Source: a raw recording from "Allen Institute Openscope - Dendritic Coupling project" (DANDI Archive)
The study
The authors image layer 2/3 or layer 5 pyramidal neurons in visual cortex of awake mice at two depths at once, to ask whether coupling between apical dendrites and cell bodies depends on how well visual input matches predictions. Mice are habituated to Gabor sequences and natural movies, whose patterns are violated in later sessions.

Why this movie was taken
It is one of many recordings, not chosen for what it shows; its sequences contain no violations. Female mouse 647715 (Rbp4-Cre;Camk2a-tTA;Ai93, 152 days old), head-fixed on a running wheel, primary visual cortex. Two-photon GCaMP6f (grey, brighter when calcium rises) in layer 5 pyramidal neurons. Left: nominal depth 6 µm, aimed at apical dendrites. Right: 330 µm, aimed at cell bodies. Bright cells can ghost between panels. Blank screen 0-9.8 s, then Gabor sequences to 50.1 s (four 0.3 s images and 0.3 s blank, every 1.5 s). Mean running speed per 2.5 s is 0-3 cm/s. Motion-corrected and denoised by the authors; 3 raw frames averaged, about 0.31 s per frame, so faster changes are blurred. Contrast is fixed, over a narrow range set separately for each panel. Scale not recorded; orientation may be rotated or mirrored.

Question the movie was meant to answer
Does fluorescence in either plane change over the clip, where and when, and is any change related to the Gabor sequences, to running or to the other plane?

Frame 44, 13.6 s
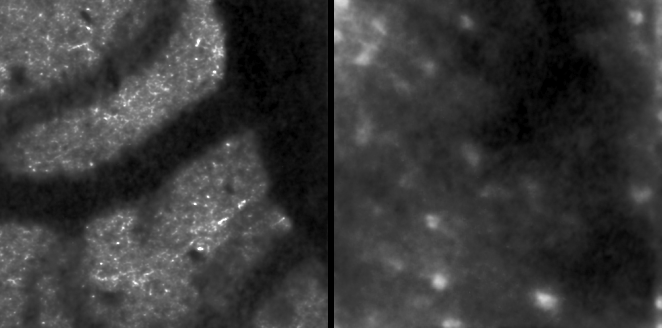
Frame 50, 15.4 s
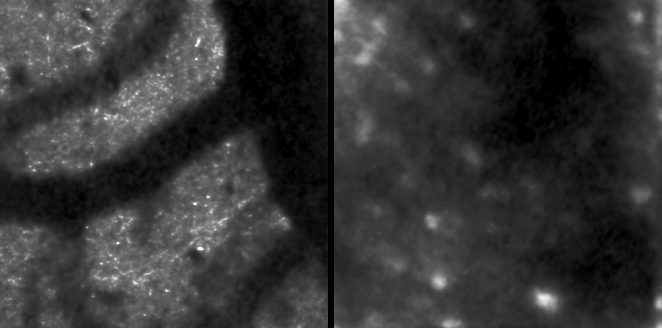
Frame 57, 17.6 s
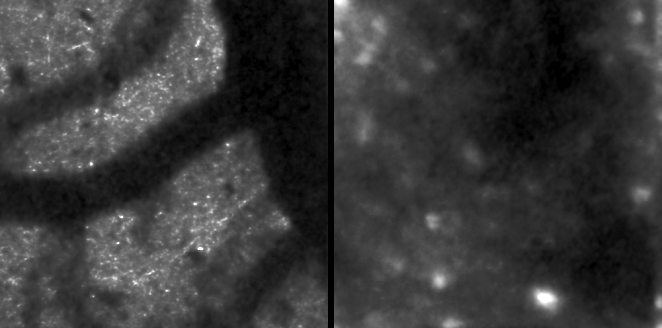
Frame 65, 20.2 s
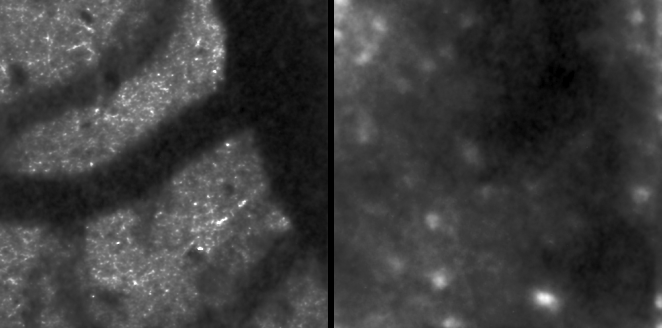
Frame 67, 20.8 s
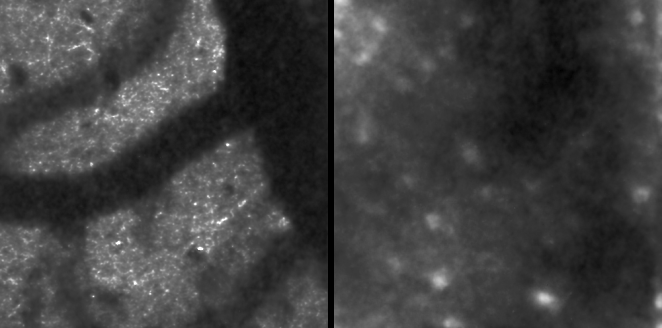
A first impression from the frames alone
A single tuft dendrite flares only around the start of Gabor sequences, on about one sequence in three. Seen: brief flares begin near 12.9, 20.2, 21.7, 23.3, 32.2, 35.3, 45.7, 47.3 and 48.9 s, each within about 0.4 s of a sequence start and lasting a few hundred milliseconds, while nearby puncta hold steady. The same dendrite skips 18 of 27 sequences and shows no flare in the 9.8 s blank. No resolved deep cell has this timing. Established: layer 1 carries feedback and thalamic input to tufts. Inference: input tied to the sequence boundary reaches this tuft only on some trials. The dendrite was picked out after watching many, so the locking needs an independent test on other sequences.

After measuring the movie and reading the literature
One dendrite's flashes follow the Gabor sequence rhythm
In one 50-second recording from a mouse's visual cortex, one streak of nerve-cell branch lit up nine times, each time within about 0.3 s of the nominal start of a repeating picture sequence, which is most simply a response to the pictures, although nine flashes in four groups cannot fully rule out coincidence.

Layer 5 pyramidal cells send a tuft of dendrites to the cortical surface. Here a streak of such dendrite brightens nine times while Gabor sequences repeat every 1.5 s. All nine flares are real, and all nine start within about 0.3 s of a nominal sequence start.

How firm is the locking? Among 78 active superficial spots this dendrite is the most strongly locked; none of 3000 simulated surveys matched it, and no other tested period did as well. But that test treats flares as independent, and they come in four groups. Keeping the groups intact gives p = 0.009 before correction for the spots screened, and the four leading flares alone give 0.025. Lower event thresholds weaken the locking. Silence on the blank screen could be chance (p = 0.14). No spot in three other Gabor movies is locked as strongly, and a roughly matched dendrite in the same mouse the next day is unlocked at all three sites tested. I therefore hold stimulus drive as likely, not proven.

It is not an isolated dendrite. A patch about 130 pixels away, across the large vessel, brightens in eight of the nine flares. Its correlation, 0.92, exceeds every one of 214,689 other distant pairs and equals the published value for sibling tuft branches. One parent cell is likely, though untraced. No deep cell shares the rhythm; planted spots with this flare train were recovered 16 of 16 at moderate brightness and 8 of 16 when faint, so a faint or out-of-plane soma would be missed.

Responding on nine of 27 sequences needs no occasional boundary signal. In the sister experiment each sequence takes one of four orientations at random, so a tuned cell would respond on some only. Whether that holds here, and whether orientation decides, is untested.

Processing matters. Frame averaging blurs onset to about 0.3 s, so first-image onset, last-image offset and anticipation cannot be told apart. A slow rise that seemed to gate the flares is produced by processing: it surrounds isolated events in eight of eight denoised panels and in neither panel of the undenoised movie. Its edges, about 30 raw frames away, suggest a denoiser window. Pre-event ramps in these denoised files should not be read as biology. The flares themselves are unlikely to come from processing, though undenoised frames were unavailable.

The record describes no such dendrite. The nearest paper opened, PMC10192216, describes single-sequence traces from consistently responsive dendrites under this stimulus. What is new is only this instance.

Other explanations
1. Coincidence, or an intrinsic ~1.5 s rhythm within bouts that happened to align: 0.15. For: only 4 groups, p = 0.009 uncorrected; no repeat in 3 Gabor movies. Against: uniform-time family-wise 0 of 3000; spacing inside groups is itself 1.5 or 3 s.
2. Boundary-specific top-down input reaching this tuft on some trials (first reader): 0.07. For: layer 1, timing at the boundary. Against: a distant patch joins 8 of 9; the boundary is also a visual transient; 0.31 s frames cannot separate A onset, D offset and anticipation.
3. Slow state or focus drift gating: 0.03. Pre-flare level is higher on flare sequences (13.9 against 7.7 units, p = 0.0002), but a step within ~3.15 s either side of isolated events occurs in 8 of 8 denoised panels and in 0 of 2 panels of the undenoised movie. So this measure cannot show gating.
4. Local spike in one branch: 0.03. The distant patch argues against; its one miss leaves room.
5. Motion or crosstalk: 0.02. Shift <=0.1 px; same-spot deep r = 0.33-0.35, diffuse, no cell.
6. Running: 0.03; only 2.5 s means are given, so brief movements are untested.
7. Denoiser creating the flares or the distant synchrony: 0.02. 0 of 214,689 other distant pairs match that correlation.

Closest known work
PMC10192216 (opened, passages), nearest: same Rbp4;Ai93 line, distal apical dendrites, 1.5 s A-B-C-D-G sequences, consistently responsive ROIs with single-sequence traces. Left as new: only this instance in a dual-plane recording, with a distant synchronous patch.
PMC10860604 (opened, passages): same stimulus, random mean orientation per sequence; sequence-averaged L5 dendrite and soma responses. Differs: violations.
PMC6974354 (opened, passages): L5 tuft events in awake V1 mostly tuft-wide, increased by visual stimulation. Differs: sparse labelling, reconstructed cells.
PMC12094227 (abstract only): ramping between images; spikes, a task.
No paper describing the denoiser was found.

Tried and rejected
Slow-state gating: p = 0.0002, rejected because the pedestal is in 8 of 8 denoised panels and 0 of 2 undenoised. Its width, ~3.15 s = 30 raw frames, suggests the denoiser's window; that algorithm is inferred, not documented here. Population locking in this panel: mean n*R^2 1.14 against 0.94 +/- 0.23 at other periods, not significant. Deep cell beneath: none. Next-day repeat: 0 of 3 sites. Clustering of flare sequences: p = 0.23. 'Never on blank' as evidence of visual drive: p = 0.14, too weak.

